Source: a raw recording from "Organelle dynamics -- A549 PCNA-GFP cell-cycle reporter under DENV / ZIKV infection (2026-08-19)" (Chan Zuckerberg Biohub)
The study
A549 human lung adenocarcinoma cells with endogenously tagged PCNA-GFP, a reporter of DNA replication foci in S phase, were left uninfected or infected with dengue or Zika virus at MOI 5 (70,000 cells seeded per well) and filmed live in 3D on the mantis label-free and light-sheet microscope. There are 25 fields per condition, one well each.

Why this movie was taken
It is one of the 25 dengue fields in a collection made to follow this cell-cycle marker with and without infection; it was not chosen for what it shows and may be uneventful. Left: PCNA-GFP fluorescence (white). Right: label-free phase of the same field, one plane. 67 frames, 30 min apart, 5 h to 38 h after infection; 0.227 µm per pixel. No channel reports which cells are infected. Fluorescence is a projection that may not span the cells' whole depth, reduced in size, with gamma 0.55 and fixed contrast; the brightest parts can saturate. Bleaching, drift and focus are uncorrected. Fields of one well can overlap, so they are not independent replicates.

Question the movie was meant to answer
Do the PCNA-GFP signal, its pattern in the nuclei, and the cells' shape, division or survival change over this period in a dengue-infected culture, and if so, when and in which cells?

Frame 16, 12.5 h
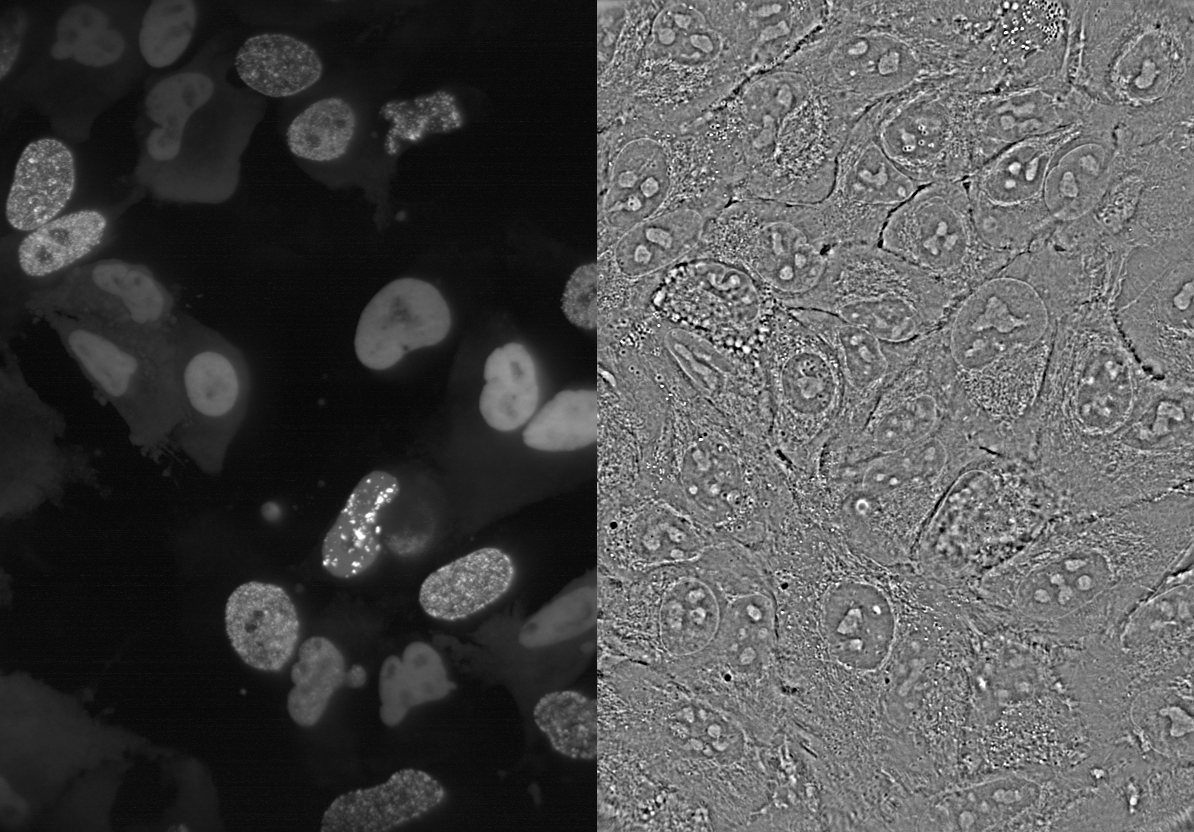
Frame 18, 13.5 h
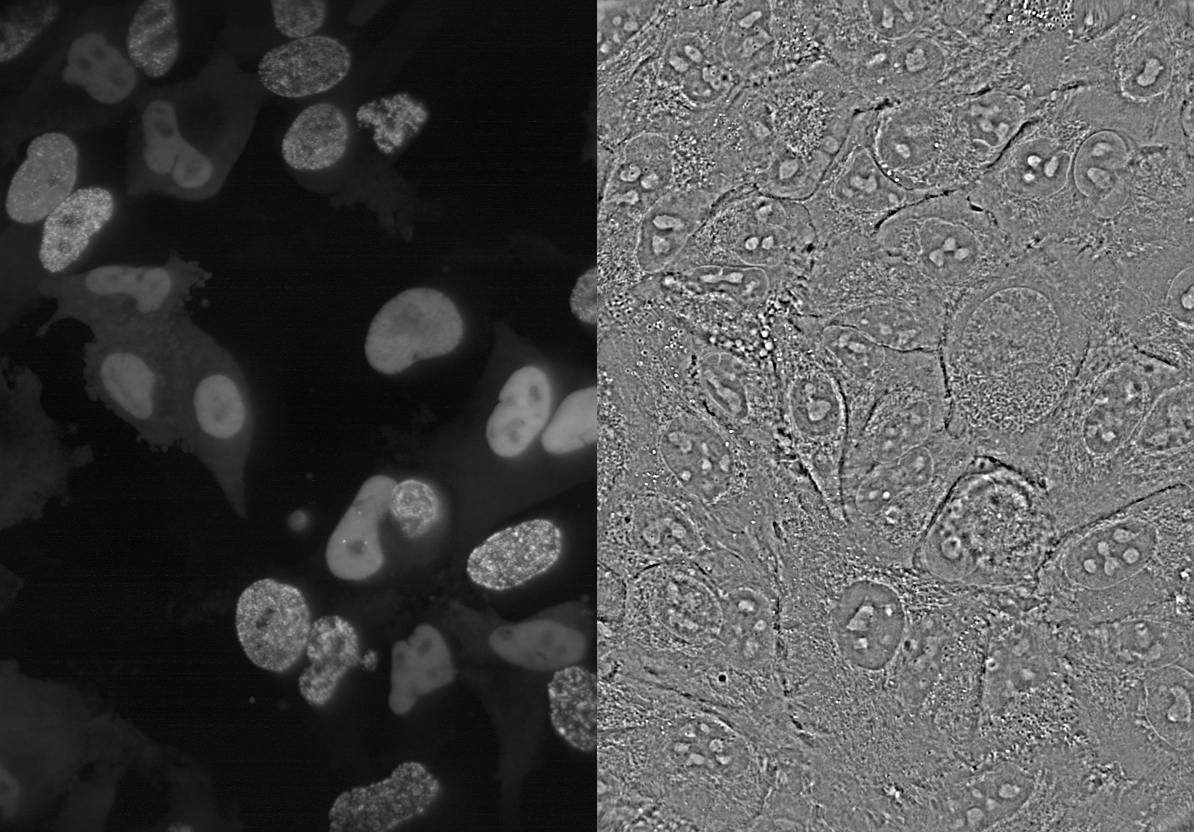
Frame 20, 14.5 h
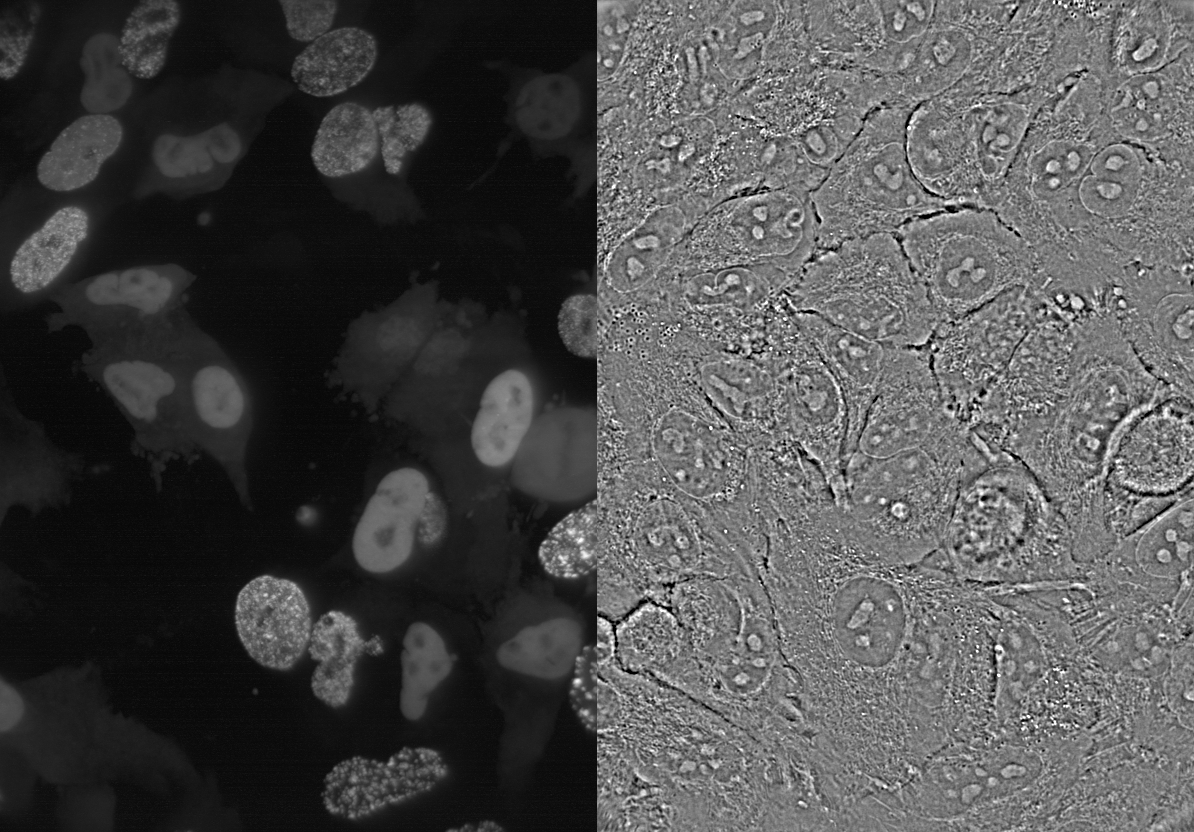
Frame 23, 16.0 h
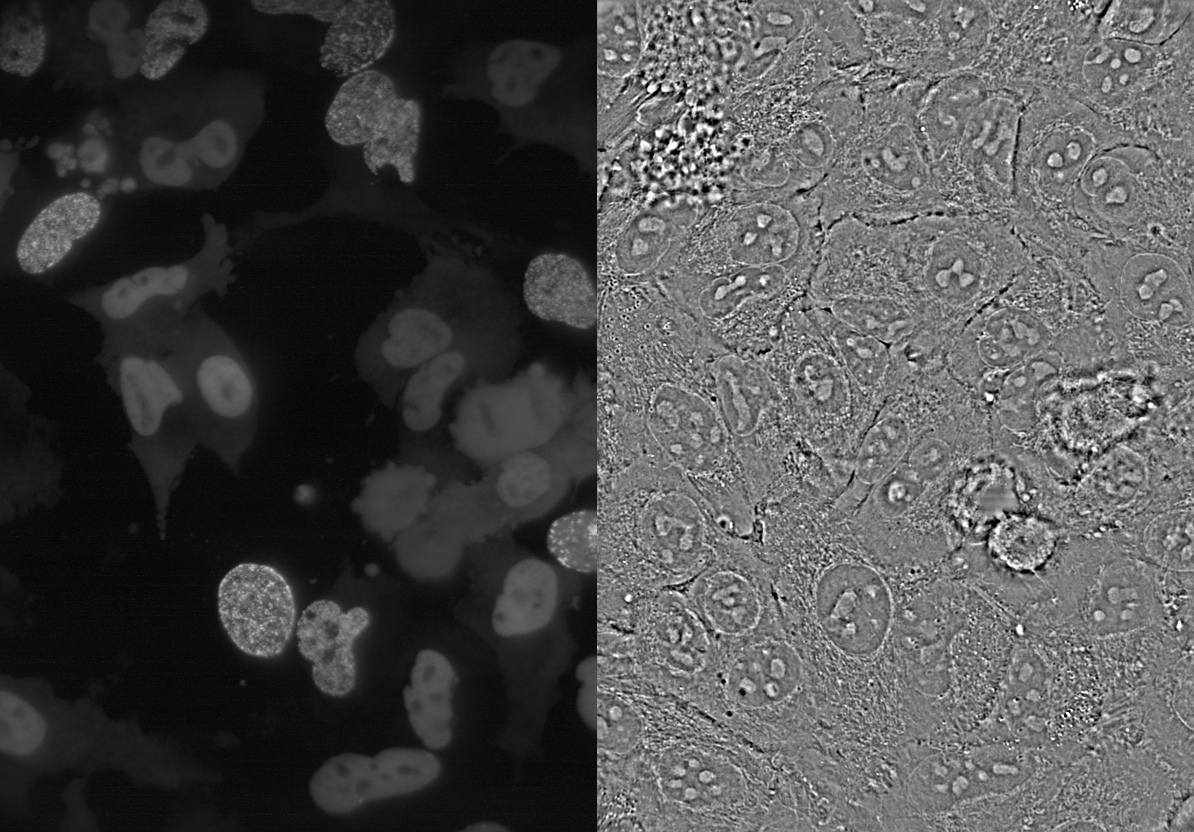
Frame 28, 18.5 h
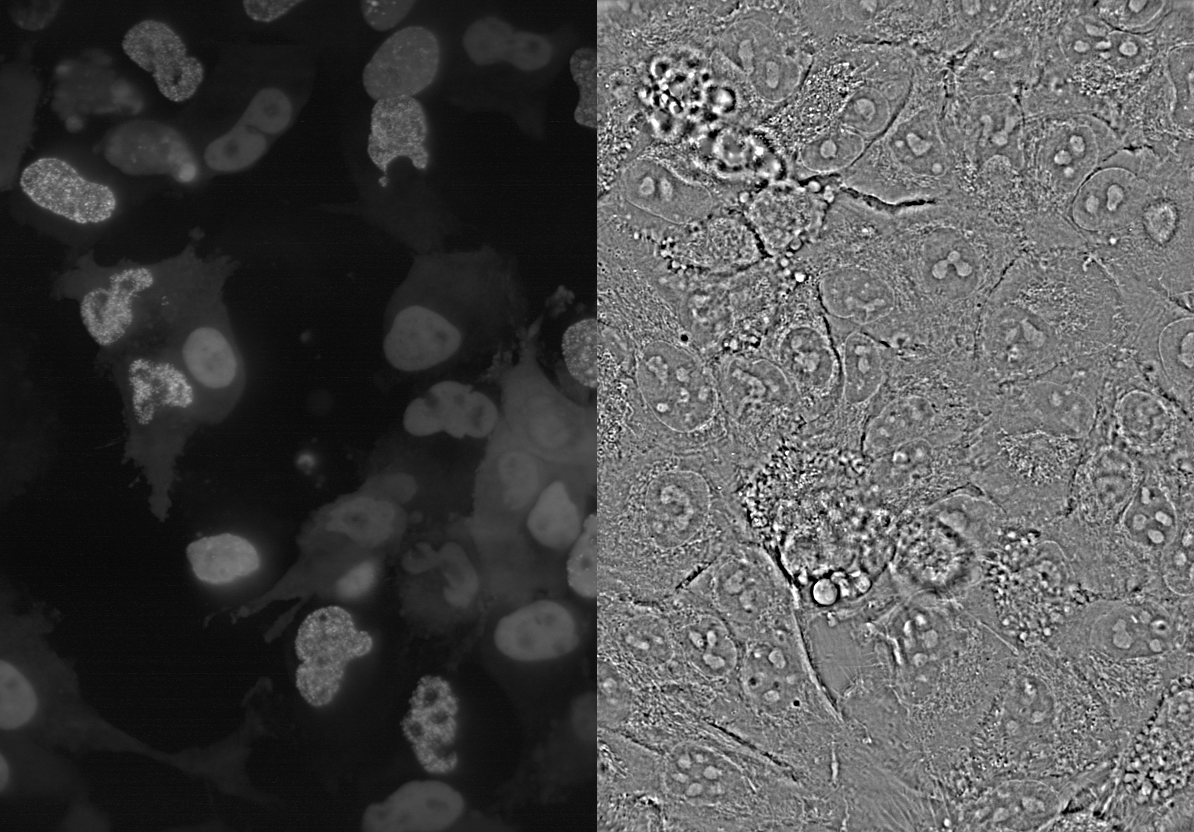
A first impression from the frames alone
A nuclear satellite replicates with its nucleus and seems to be drawn back in during S phase. A small PCNA-GFP body lies beside the lobed nucleus at 12.5 h and looks joined by a narrow neck at 13.0 to 15.0 h. It turns speckled when the main nucleus enters S. It then becomes a broad lobe (16 to 18.5 h), a blunt bulge (21 to 23 h), and is barely distinct by 25 to 26.5 h while the nucleus enlarges and rounds. The nucleus completes a coarse late-S stage and goes on to mitosis. Nuclear buds are usually discussed as DNA being extruded or as remnants of missegregation. Inference: here nuclear growth in S phase may reabsorb a bud whose envelope was import- and replication-competent. The earlier notes recorded the bud but not its resorption or its later successful cell cycle.

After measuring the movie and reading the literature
A pinched nuclear lobe broadens during DNA replication
In one lung-cancer cell of the dengue well, a lobe of the newly formed nucleus narrowed to a stalk, began copying DNA together with the rest, then broadened and shrank to a small bulge; of six lobes or nubs followed by eye in four movies, three became much less distinct during DNA replication and three persisted.

What cannot be settled comes first. These are projections without lamin or DNA labels, so continuity of the lobe in 3D, and the force that changed it, are untested. A projection is unlikely to invent a thin neck if it spans the lobe, but it can turn a folded-over lobe into a broad junction, and it may miss part of the depth.

The focal event is visible, but its start was misread. The body is not a satellite. The mother divides at about 7 h and leaves two multi-lobed daughters. In one, the right-hand lobe is broadly continuous until 11.5 h, then narrows from 5.2 um to 1.3-2.2 um at 13-14.5 h. A strict threshold breaks the neck for two frames; a faint bridge is visible with gain. Replication texture rises in lobe and body together at 12.5-13 h, as expected for a connected nucleoplasm.

At 15.0 h the junction is 5.3 um wide. The protrusion falls from 4-5 um to 2.8 um and, by 25.5 h, to 0.5 um, but is 1.8 um again in G2; the timing changes with the reference disc. A notch remains until mitosis at 31 h. The protrusion was reduced, not erased. The lobe is brighter than the body at 15-18.5 h, and a few pixels near its tip reach 1.83 times the body at 21 h, so partial fold-over remains possible.

It is not a general rule here. Of six protrusions followed by eye, three became much less distinct in S: this one, one in an uninfected field and one in a Zika field, where creases remained. Three persisted: two in another uninfected field, and a nub on the focal cell's own sister. These were picked because they were visible, so they give no rate. A coarse count of 45 S-phase tracks found no smoothing and no link with growth, with poor capture of lobed nuclei. An infected state is not needed, since an uninfected cell does something similar.

Nuclear growth as cause rests on one coincidence: area rises about 9% in the step in which the neck opens. Fluctuating cytoskeletal force explains it as well.

The record has no paper. Blebs formed after mitosis and either reabsorbed in interphase or kept until mitosis are described in PMC13761373, and stalked buds frequent in early S in PMC3206950. What is left is one replication-foci record of a pinching lobe. A 3D stack with lamin and DNA labels, and unselected bud fates scored against S phase, would be the next test.

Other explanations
Percentages overlap where causes can coexist. (1) The lobe folds over, tilts or rotates against the nucleus rather than being drawn in: about 25%. For: lobe/body brightness up to 1.57 at 15-18.5 h; brightness near the tip on the axis up to 1.83 as late as 21 h (a few pixels, foci-dominated); the lobe shifts to the upper right between f20 and f21. Against: the outline stays continuous and lobe/body in a check is 0.7-0.9 at 21.5-27.5 h. (2) Separate micronucleus fusing in interphase: about 3%; its origin as a lobe opposes it. (3) Bleb or herniation with a weakened lamina, reabsorbed: about 20%; dimmer bud (0.67-0.69 of body at 12-12.5 h) fits, but there is no lamin or DNA label. (4) Dengue effect: about 5%; an uninfected cell does similar things, and no channel marks infection. (5) Cytoskeletal or neighbour force independent of S: about 40%; the B_2_0008 lobe narrows and widens more than once in S.

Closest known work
PMC13761373 (passages opened) is the nearest: NLS-GFP time-lapse of nuclear blebs in MEF and HT1080. Blebs form mostly within 12 h after mitosis; in MEF they split 50/50 between reaching mitosis and being reabsorbed in interphase (absent = not protruding more than 1 um). Same: timing after mitosis, interphase reabsorption, persistence in others. Different: no replication marker. By its 1 um rule the focal bulge is not clearly absent. PMC3206950 (passages opened): stalked nuclear buds in COLO 320, most frequent in early S, coupled to membrane blebbing and extrusion. PMC6726894 (abstract; the words searched on opening gave nothing useful): nuclear envelope flattens from G1 to S. PMC7502055 and PMC9968706 (abstracts only): micronuclei persisting or reincorporated (at mitosis in PMC7502055). PMC11883270 (abstract only): blebs hold about half the body's DNA density. Left as new: only the replication-focus record of one lobe as it pinches and broadens.

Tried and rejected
First segmentations merged neighbours or clipped the nucleus and were discarded. The bud mask of a check lost the lobe after f22 because the opening disc was too small; replaced by checks. Phase did not resolve the lobe's boundary in its single plane. The width measure was unreliable in the uninfected movies, so those cells are judged by eye. The population test was null and low-powered. A general claim that S phase reabsorbs buds was dropped on the 3 of 6 count.

